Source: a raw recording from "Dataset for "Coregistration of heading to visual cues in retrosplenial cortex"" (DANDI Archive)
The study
The authors image calcium activity in posterior dysgranular retrosplenial cortex of awake, head-fixed mice in a round, air-floated chamber with visual cues on its wall, and ask how this cortex relates the sense of heading to visual landmarks. The collection covers several cue patterns and ways of changing heading, in local neurons or incoming axons.

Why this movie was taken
It is one of many recordings, not chosen for what it shows. A motor turns the chamber (wall and floor) around female mouse SKKS089, with the first of two wall-cue sets that are swapped between recordings; this is the first rotation block, lit according to the protocol. Excitatory neurons express GCaMP6s (Slc17a7-Cre; brighter when calcium rises with firing). One two-photon fluorescence panel, 1.63 µm per pixel. The 150 frames cover 0 to 59.6 s, 0.4 s apart, each averaging 4 raw frames (timed at 10 frames/s as in the paper; the file states about 20). Heading starts at 349° and changes throughout; full turns end at 17.2, 34.6 and 52.1 s. Cue positions are not recorded. Sideways motion was corrected, focus shifts and bleaching were not; images are lightly smoothed, contrast is fixed, and orientation may be rotated or mirrored.

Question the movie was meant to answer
Does the activity of individual neurons vary with heading relative to the chamber, and is any such pattern repeated across turns?

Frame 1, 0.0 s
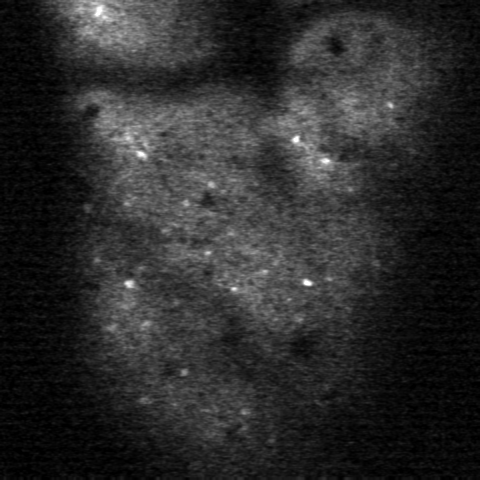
Excitatory neurons in this patch of dysgranular retrosplenial cortex are mostly at low calcium as the block opens, with a few standing well above the rest. The tissue is a mesh of dendrites and axons (neuropil) that gives the diffuse GCaMP6s haze, with scattered compact bright spots that are probably cell bodies. The dark bands and holes are probably blood vessels, which lack the indicator and shadow the tissue below them.

When a neuron fires, calcium enters through voltage-gated channels and binds GCaMP6s. The sensor brightens within a fraction of a second and fades over a second or more, so each signal lags and smears the spiking, and with it the heading at which firing occurred.

In other work, retrosplenial cortex combines visual landmark input with head-direction signals relayed through the anterior thalamus. Here the head is fixed while the chamber turns, so the wall cues sweep past without normal vestibular drive. A heading-tuned cell should brighten at a similar heading on each turn.

At 349°, the brightest spots lie beside the dark band near the upper vessels and in the mid-field. One frame cannot tell whether these cells are firing or simply have high resting fluorescence from heavy expression or poor health; only their change over successive turns can.

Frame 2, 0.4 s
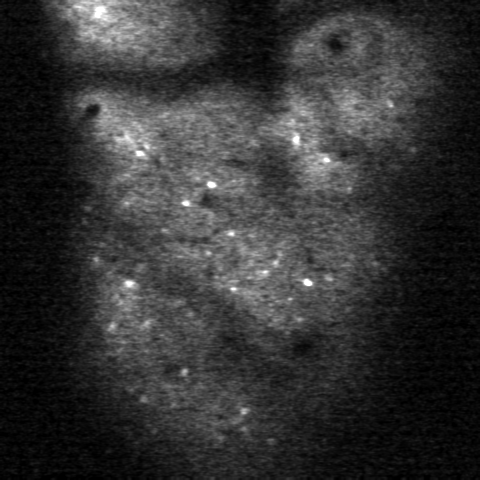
At least three mid-field neurons probably fire a burst here. Two flank the small dark gap and a third lies below them. All were only faintly above the neuropil at 0.0 s, and the third gains nearly as much signal as the flanking pair. One cell lower in the mid-field rises more modestly, while the cells that were already bright change little.

A rise this large within 0.4 s fits calcium entering during several closely spaced spikes, since GCaMP6s responds weakly to single ones. The near-simultaneous rise could reflect shared input, such as a cue passing or an arousal change, and the neuropil haze brightens with it by nearly a fifth across the tissue.

The fine texture of the tissue is not yet stable in these opening frames, so a small focus change may add to the rise.

The chamber turns only about 8° per frame, so this is one candidate response near the starting heading. Heading tuning would predict a repeat shortly after 17.2 s.

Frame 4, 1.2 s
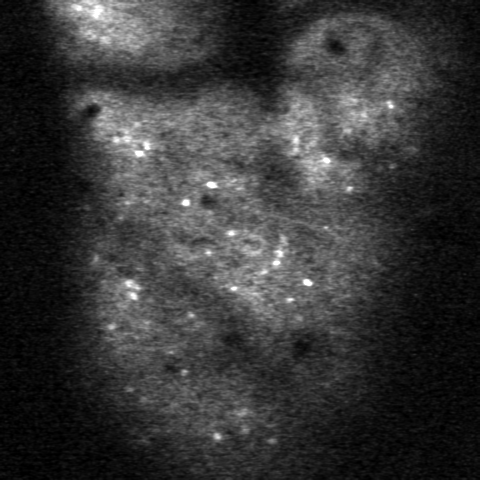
Many neurons probably begin firing within the same half second. Between 0.8 and 1.2 s about twice as many cells brighten sharply as dim: several scattered spots appear, the lower-left one gains a bright partner, and one near the bottom of the field switches on. The spot near the right-hand vessel dims while a close neighbour appears, and a thin process (dendrite or axon) comes into view.

A joint change like this could come from the plane moving a few micrometres as the awake brain shifts. However, the vessel gaps and the fine texture between cells stay the same from 0.8 to 1.2 s, and the neuropil brightens along with the cells, so shared drive is the likelier cause. Arousal or the onset of the moving scene could provide it.

The two neurons beside the mid-field gap stay bright, which fits slow GCaMP6s decay or continued firing.

The clearest gradual rise is a curved chain of spots lower in the mid-field, which brightens over successive frames. It may be one process or several neighbouring cells.

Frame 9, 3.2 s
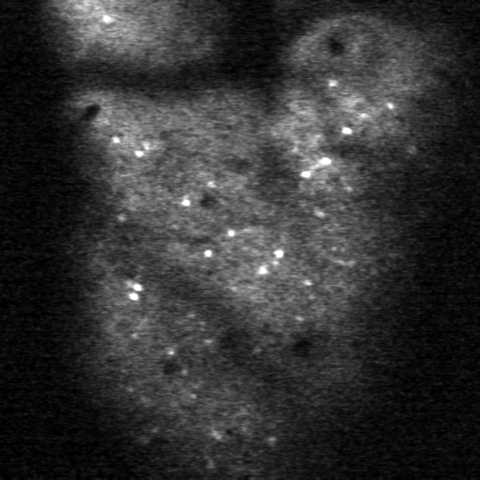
Different neurons are now rising and falling at different times, which looks like staggered firing. The upper cell of the curved chain brightens by 1.6 s and stays bright. Its lower neighbour climbs later, to 3.2 s, while the spot between them fades, so the chain is probably several cells rather than one process.

Near the right-hand vessel, one cell brightens by 1.6 s and another by 2.4 s, the latter joined to an already bright neighbour by a thin process, possibly a dendrite. A mid-field cell climbs through 3.2 s.

The two neurons beside the gap now part ways: one holds until about 2.4 s and has lost roughly a third of its signal by 3.2 s, as expected when calcium is pumped out after firing, and the other stays bright. This weakens the idea of shared input to that pair.

Staggered peaks over about 40° of turning would fit cells preferring different headings, but slow depth drift could contribute, and only later turns can test tuning.

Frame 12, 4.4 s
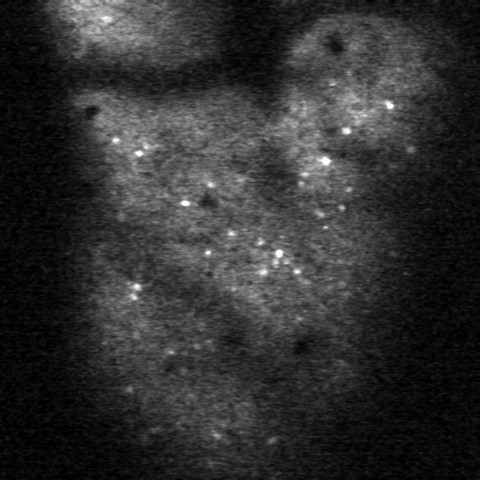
The active set of neurons is turning over, with several cells losing calcium while others gain it. The lower cell of the curved chain weakens after its 3.2 s peak, and two mid-field cells to its left also dim, as expected when firing stops and calcium is cleared. Near the right-hand vessel, the pair splits: one cell stays bright while its partner, still clear at 4.0 s, is weak by 4.4 s, and the process joining them is lost by 3.6 s.

The clearest rise from quiet is in a cell flanking the chain's lower end, which climbs from nothing at 3.2 s to bright at 4.4 s, probably through repeated spiking. A small cell beyond the right-hand vessel also jumps between 4.0 and 4.4 s. The bright outer right-hand cell only regains the strength it had near 2 s.

Other small spots emerge around the chain, whose upper cell stays bright. Vessel gaps and tissue texture change no more than they do from frame to frame, so this turnover is probably mostly firing. The chamber turned about 25° here, making the flanking cell a tuning candidate to check around 21.5 s.

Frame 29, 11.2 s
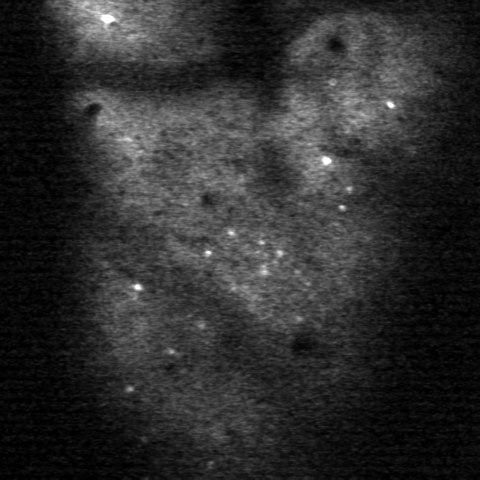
Neurons are firing in separate episodes across about 140° of turning, and at least one fires in more than one. The upper cell of the curved chain dims from about 6 s to a brief low at 7.6 s. It is bright again by 8.4 s and at 10.0 s, then falls by 11.2 s, as renewed spiking followed by calcium clearance would do. Two episodes within one turn argue against a single narrow preferred heading, though broad, two-peaked or non-heading activity remains possible.

A cell beside the mid-field dark band builds from about 5.6 s, peaks near 8.4 to 8.8 s and fades by 11.2 s. A cell beyond the right-hand vessel peaks at 8.8 to 9.2 s and stays fairly bright. Both are tuning candidates to check around 26 s. The cell beside the small gap loses most of its signal between 5.6 and 8.8 s, while the topmost cell, bright since about 3 s, brightens again from about 5 s.

The outer right-hand cell stays bright throughout, so it does not look narrowly tuned. The upper-left pair fades over 1 to 2 s, about as fast as calcium clearance would predict.

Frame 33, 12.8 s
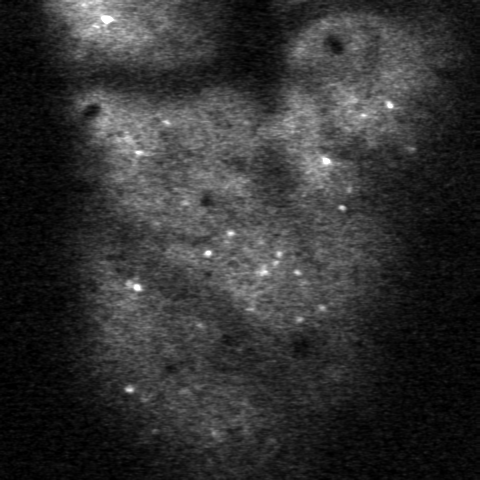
Two neurons just below the upper-left vessel probably fire in sequence. The one nearer the vessel is faint at 11.6 s, peaks at about 12.0 s and is dimming slightly by 12.8 s. Its neighbour emerges at 12.0 s and is clear at 12.4 and 12.8 s. Onsets about 0.4 s apart, or 8° of turning, fit burst firing driven by neighbouring headings, but equally a shared input reaching them unevenly. If they are heading-tuned, both should brighten again, in the same order, near 29 to 30 s.

In the lower-left pair, the weaker partner rises to 12.4 s and then fades beside a cell that stays bright throughout. A steadily bright cell like this says little about heading.

Around the curved chain, one cell fades by 12.4 s and returns at 12.8 s, just as several neighbours and cells elsewhere in the field appear. The tissue between them does not change, so this is probably a joint burst under shared drive, which makes it weak evidence for heading.

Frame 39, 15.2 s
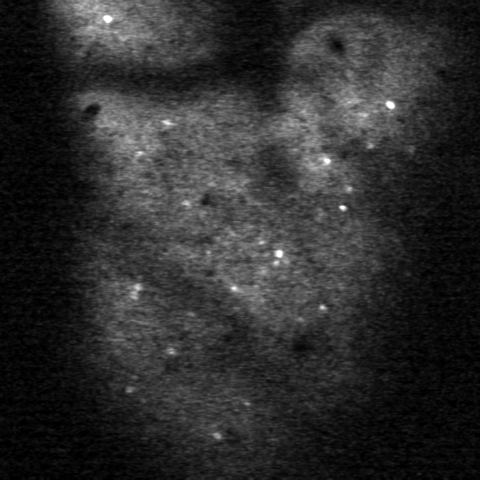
The upper cell of the curved chain probably fires another strong burst, after its earlier episodes near 2 and 9 to 10 s. It jumps between 12.8 and 13.2 s, peaks around 13.6 to 14.0 s and is only slightly dimmer by 15.2 s, as sustained spiking and slow GCaMP6s decay would give. It reaches the display ceiling, so its size cannot be compared with the earlier episodes. A third episode in one turn argues further against one narrow preferred heading. The adjoining cell brightens with it more weakly, through shared drive or spilled fluorescence. This burst should recur near 30.5 s if heading drives it.

Two neurons to their left lose signal. One fades over about 2 s, as calcium clearance predicts. The other drops mostly within 0.4 s, fast for GCaMP6s, though the surrounding tissue shows no matching depth shift. A cell below the chain emerges at 13.2 s and persists.

The lower-left cell I called steadily bright dims after 13.6 s. Below the upper-left vessel, the nearer neuron fades by 14.4 s and returns at 14.8 s, weakening the single-sequence idea.

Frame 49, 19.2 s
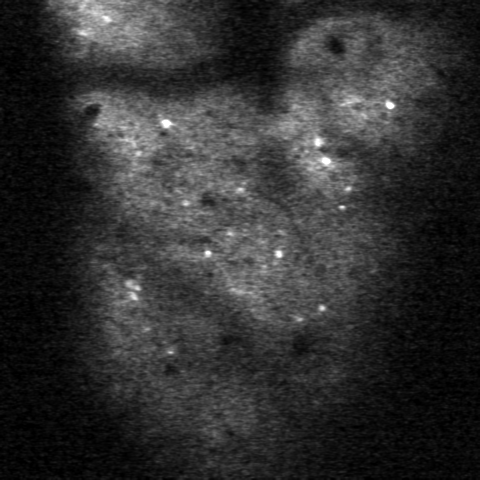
The neurons have completed one turn, and their firing at the revisited headings gives little support for heading tuning so far. Of the two cells flanking the small mid-field gap, one shows a weak rise near 18.0 s, no larger than at 16.0 s, and the other stays near background; the spot that appears near it at 19.2 s is a different cell. Their joint burst at 0.4 s is therefore not repeated.

Before the turn ended, a left mid-field cell fired the cleanest transient of this interval: it rises from 16.0 s, peaks at 16.4 s and decays over the next 2 s, as one burst followed by calcium clearance would. It was silent earlier in the turn.

Near the right-hand vessel, a cell above a persistently bright neighbour brightens abruptly between 18.8 and 19.2 s. It was quiet at this heading in the first turn, and it is not the cell that rose by 2.4 s, so this is no repeat. A mid-field cell also jumps, probably a burst.

The upper chain cell dims but never goes quiet, so its return to the same heading is uninformative. The topmost cell dips near 18.4 s and then recovers.

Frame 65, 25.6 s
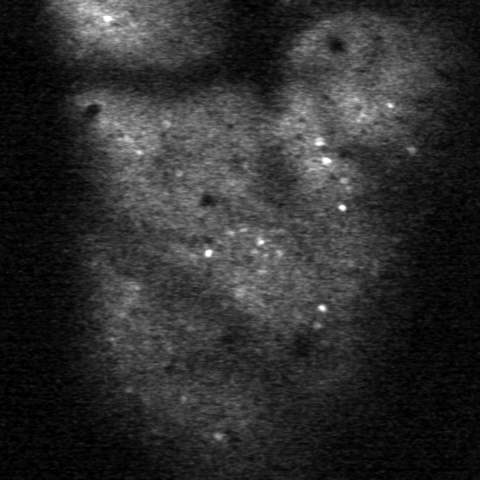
Neurons in the lower mid-field probably fire one after another as the chamber turns through headings about 110° to 175° past the start. Two cells emerge from about 21.6 s, peak near 22.4 s and have largely faded by 24 s. By then the upper chain cell, bright at 19.2 s and lost by 21.2 s, has recovered, and it fades as an adjoining cell emerges at 24.4 s and strengthens. One of the first pair, the cell flanking the chain, rose at this heading in the first turn too, peaking at 4.8 s, and the adjoining cell followed it then at 8.8 s. That order roughly repeats.

The cell beyond the right-hand vessel climbs to a peak near 25.6 s, against about 9 s in the first turn. A neighbour closer to the vessel, barely visible at 8.8 s, brightens modestly by 25.2 s.

The cell above the persistently bright one near that vessel has faded by about 21.6 s and returns at 25.6 s, so one narrow preferred heading is unlikely. A neuron near the bottom of the field bursts at 22.8 to 23.2 s and decays slowly.

Below the upper-left vessel, a cell holds until 22.4 s, then fades over about 3 s, as calcium clearance would predict.

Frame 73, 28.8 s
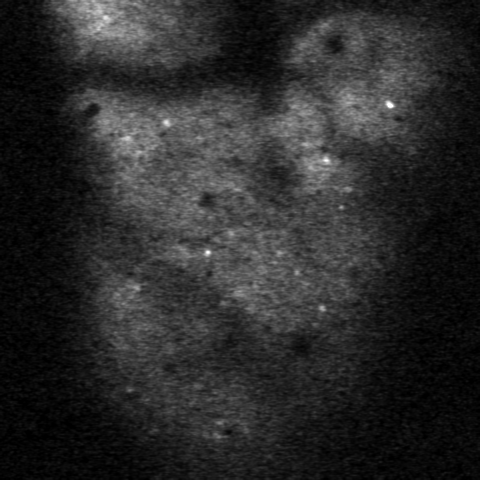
Firing subsides across much of the field through this part of the turn, and calcium drains from several cells at different times. Two cells, one in the lower mid-field and one beyond the right-hand vessel, lose nearly half of their signal between about 26 and 27 s. The brightest mid-field cell, left of this group, holds until about 27.6 s and then fades, as calcium clearance after firing would give.

The persistently bright cell near the right-hand vessel stays strong to 27.6 s and then dims, so high resting fluorescence alone no longer explains it. The cell above it fades too.

The outer right-hand cell, in the tissue above that vessel, does the opposite: after dimming since 22 s it is at its weakest at 26.8 s, jumps by 27.2 s and stays bright. Bleaching or a uniform loss of focus would not do this. If heading drives it, it should rise again near 44.5 s.

By 28.8 s very few cells are bright, and the neuropil too has dimmed by about a tenth since 27.6 s. The tissue texture stays the same, so this joint low is more likely a fall in shared drive than a depth shift.

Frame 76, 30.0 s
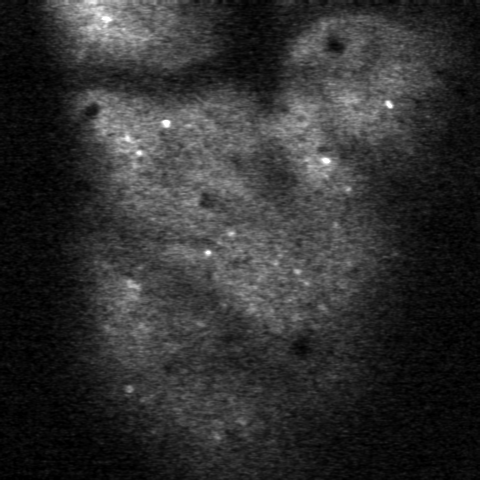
Below the upper-left vessel, several neurons gain calcium near the heading where I predicted a repeat, some support for heading tuning. The brightest here is the cell nearer the vessel that fired at about 12 s: after its fade to 25 s it climbs from 27.6 s and is strong by 30.0 s, probably as spiking adds calcium faster than it is cleared. Its neighbour from 12.4 s emerges at 29.6 s and is clear at 30.0 s. Timing and order roughly recur one turn later, although the first cell's climb is slow and starts early.

A third cell, in line with the vessel gap, also rises from 29.2 s.

Near the right-hand vessel, the formerly persistent cell brightens again at 30.0 s, while the outer right-hand cell above that vessel stays bright.

The whole field is recovering from its joint low near 29 s: more spots appear together at 30.0 s and the neuropil has regained about a tenth. Shared drive could therefore produce much of this rise, including the predicted one. The next turn should test the sequence near 46.5 to 47.5 s.

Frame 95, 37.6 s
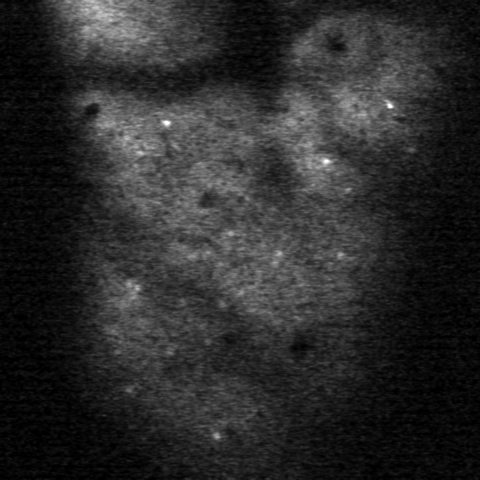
The upper cell of the curved chain probably fires again where I predicted, which makes it a stronger heading candidate. It is faint at 30.0 s, clear by 30.4 s and stronger at 32.4 s, about one turn after its burst from 13.2 s. The adjoining cell again rises with it. Both fade by 35.2 s, as calcium clearance would give. They return at 36.4 s, near the heading of the first episode around 2 s, and are weak again by 37.6 s. My earlier objection that several episodes argue against heading was too strong, because several preferred headings could repeat.

That return is less secure, because a cell near the bottom appears at 36.4 s too, which could mean shared drive.

Two neurons that had been silent since the start switch on together between 33.2 and 34.4 s, as the second turn ends: one at the right of the mid-field, which dims by 37.6 s, and one below the upper-left vessel, beneath the brightest cell there. Such late recruitment is not a repeat of anything in the first two turns. The mid-field cell left of the chain loses calcium gradually and is nearly lost by 37.6 s. The third turn should bring the chain burst near 48 s.

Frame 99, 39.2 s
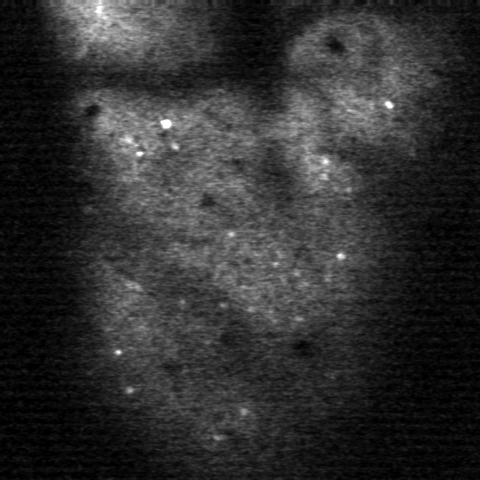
Neurons across the field gain calcium together, probably because a shared drive rises after a low near 38 s. Below the upper-left vessel, the brightest cell recovers in steps from a brief dip at 37.6 s, two neighbours are clear by 38.8 s, and a fourth cell emerges at 39.2 s. A right-hand mid-field cell brightens by 38.8 s, and a lower-left cell shows the largest rise, climbing from faint to very bright, as repeated spiking would do when calcium enters faster than it is cleared.

This heading is roughly opposite the one where cells here rose near 12 and 30 s. In other work, some dysgranular retrosplenial neurons have two opposite preferred directions (PMC6055052). The case is weak here: the brightest cell had been on since about 30 s, and one of its neighbours was first seen only near 34 s. A two-heading account predicts rises near 47 and again near 56 s.

Scattered cells, including the topmost, appear together at 39.2 s, and the neuropil brightens as well. The mid-field gap stays similar, arguing against a large depth shift, though movement probably smears spots at 38.4 s.

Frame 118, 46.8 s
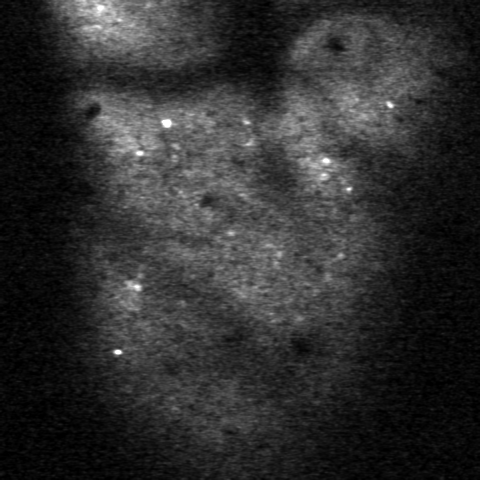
Near the right-hand vessel, one neuron fires a strong burst at a heading where it brightened before: it rises from 40.4 s, peaks at 42.8 s and has mostly faded by 44.8 s. The same cell rose modestly at 25.2 to 26.0 s and barely at 8.8 s, so its headings match closely on all three turns while its signal grows. That is the best single-cell case for tuning so far, though one match among many cells could be chance.

Beside the mid-field dark band, another neuron switches on at 40.4 s and peaks at 43.2 s, then dims and revives by 46.4 s. It is not the cell that peaked near 8.8 s, which stays quiet in both later turns.

The outer right-hand cell fails my prediction: it is bright from 39.2 s and dims by 45.6 s, where a rise was expected. The right mid-field cell loses calcium gradually after 43.2 s.

At 46.4 s many cells brighten at once, including three near the right-hand vessel and one on the left, as the tissue image briefly blurs. Several stay bright at 46.8 s when the image is steady again, so firing under shared drive probably contributes. The lower neighbour below the upper-left vessel recovers at 46.8 s, as predicted, while the brightest stays high throughout.

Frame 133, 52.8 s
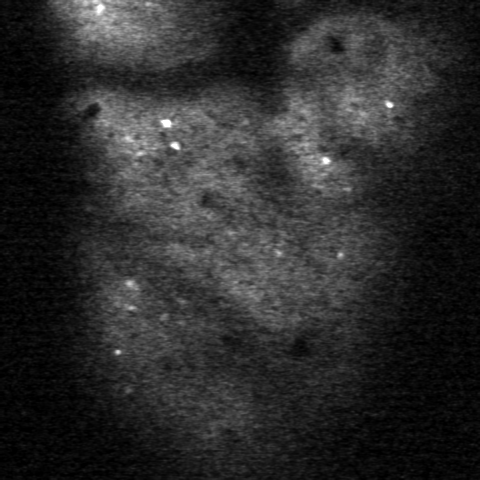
Below the upper-left vessel, one neuron probably starts firing strongly: it is modest at 48.0 s, among the brightest cells by 48.4 s, and still bright at 52.8 s. A rise this fast and a hold this long suggest a burst followed by repeated spiking, since GCaMP6s decay alone should have dimmed it. It is the cell that first appeared near 34 s, silent through the first turn, so it says nothing about a repeat of the 12 s sequence. The neighbour from 12.4 and 30 s, which did recover at 46.8 s, stays up until about 51.6 s, so that cell has now risen near the same heading on three turns. The brightest companion stays high throughout.

The upper cell of the curved chain shows no burst near 48 s. It fires from 50.0 to about 52.0 s instead, roughly 2 s (40°) later than predicted but still within the headings where it was active at the end of the first two turns. A cell farther right brightens too.

The outer right-hand cell dips at 48.0 s and recovers by 48.8 s. At 50.8 s the mid-field gap and tissue texture blur for one frame, so changes at that moment are less secure.

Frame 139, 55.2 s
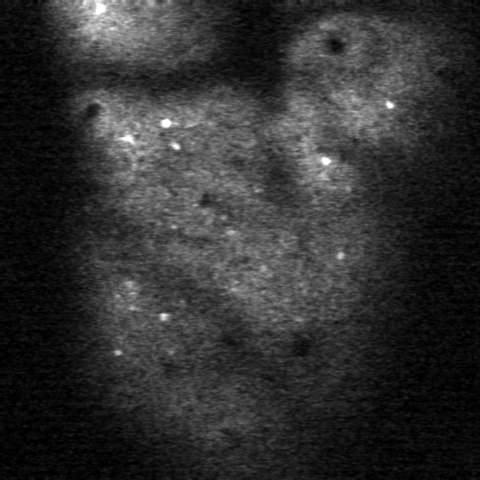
Two neurons probably fire as the fourth turn begins, though they switch on differently. The cell at the left of the group below the upper-left vessel stays weak through 54.4 s, then is bright at 54.8 and 55.2 s, as a burst would produce. A lower-left neuron climbs more gradually, from faint at 54.0 s to bright by 54.8 s, suggesting spikes that accumulate calcium. If the left cell is the one that emerged at 39.2 s, it comes about 2 s, or 40°, earlier in the turn. The lower-left neuron is not the one that climbed then and was silent at that time, so support for a second preferred heading is poor.

The neuron that I described as firing strongly from 48.4 s dims partly by 54.4 s, as calcium clearance after reduced spiking would give, while its upper companion stays high and so says little about heading.

The outer right-hand cell dips to 54.4 s and recovers, and the cell near the right-hand vessel brightens with it. The neuropil rises by about a tenth over the same frames without any change in tissue texture, so shared drive is likely and the 54.8 s onsets are not secure evidence of tuning.

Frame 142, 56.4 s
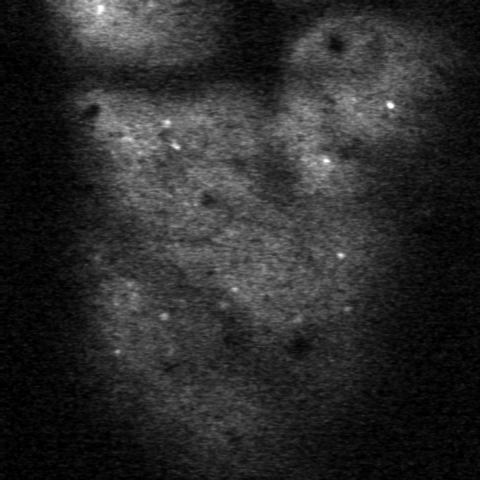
Below the upper-left vessel, at least two neurons probably fire less and clear some of their calcium. The left cell, which switched on at 54.8 s, is still up at 55.6 s and fades toward the neuropil by 56.4 s. The long-bright upper cell also falls step by step. This is close to the heading at which the group gained calcium from 37.6 to 39.2 s, so the predicted rise near 56 s has not appeared and the two-heading account weakens.

The lower-left neuron and the one near the right-hand vessel fade too, and the neuropil dims by roughly a tenth in every part of the field, which suggests falling shared drive. The outer right-hand cell and the lower companion below the upper-left vessel stay bright, so bleaching or uniform defocus is unlikely. The tissue texture is unchanged, so I see no sign of depth drift.

One lower mid-field cell rises at 55.2 s and holds its gain through 56.4 s, a modest candidate response.

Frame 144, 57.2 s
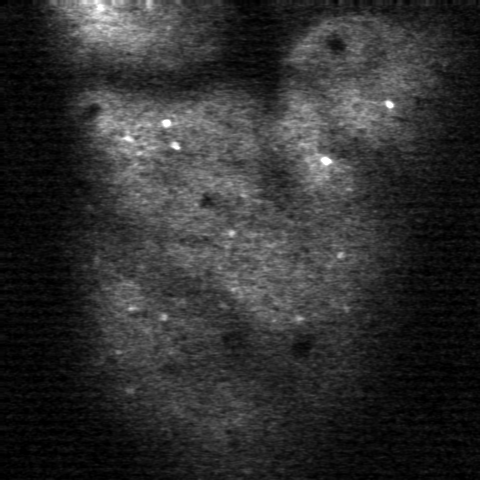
Below the upper-left vessel, neurons regain signal together, probably from renewed firing under a shared drive. The upper cell recovers sharply by 56.8 s and its lower companion strengthens. The left cell reappears at 56.8 s and is clear by 57.2 s. The neuropil brightens again by about a tenth across the field as they do so, while the tissue texture stays steady. A dip and rebound within 1 s is faster than heading change alone would suggest, since the chamber turned only about 16°.

The recovery falls within about 0.5 s of the heading where this group was bright at 39.2 s, but the upper cell began to fade near the same heading at 22.4 s, so support for tuning stays mixed.

The cell near the right-hand vessel brightens over both frames, and a mid-field cell emerges from the neuropil, probably as spiking adds calcium. The right mid-field cell and one left of it dim instead, so a uniform gain in brightness cannot explain everything.

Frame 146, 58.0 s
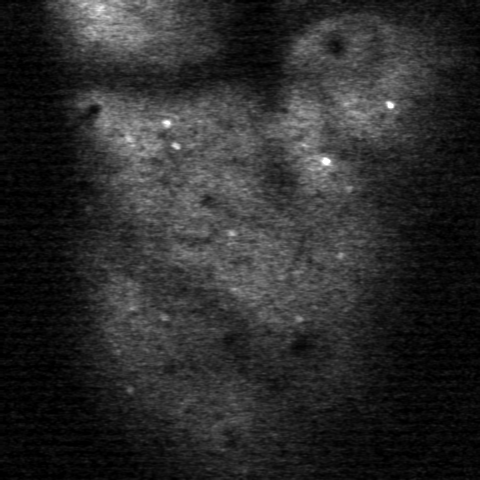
Below the upper-left vessel, the neurons lose signal again, and the neuropil across the field dims with them by about a tenth, as it did at 56.4 s. The left cell weakens by 57.6 s and is nearly lost in the neuropil at 58.0 s, while the upper cell and its lower companion dim mainly by 58.0 s. Group and neuropil have now fallen, risen and fallen at intervals of about a second, which fits a fluctuating shared drive, such as arousal or movement, better than a response to heading. In mouse visual cortex, too, neuropil fluctuates coherently across the surface independently of the stimulus (PMC5519560). The tissue texture is steady, so a depth shift is not evident.

The upper cell also began to fade at nearly this heading just after 22.4 s, but one match is weak evidence for tuning.

The mid-field cell I thought was gaining calcium dims at 57.6 s and only partly recovers, so its rise was not clearly sustained firing. Lower-left cells dim too, whereas the outer right-hand cell stays bright, arguing against uniform defocus.

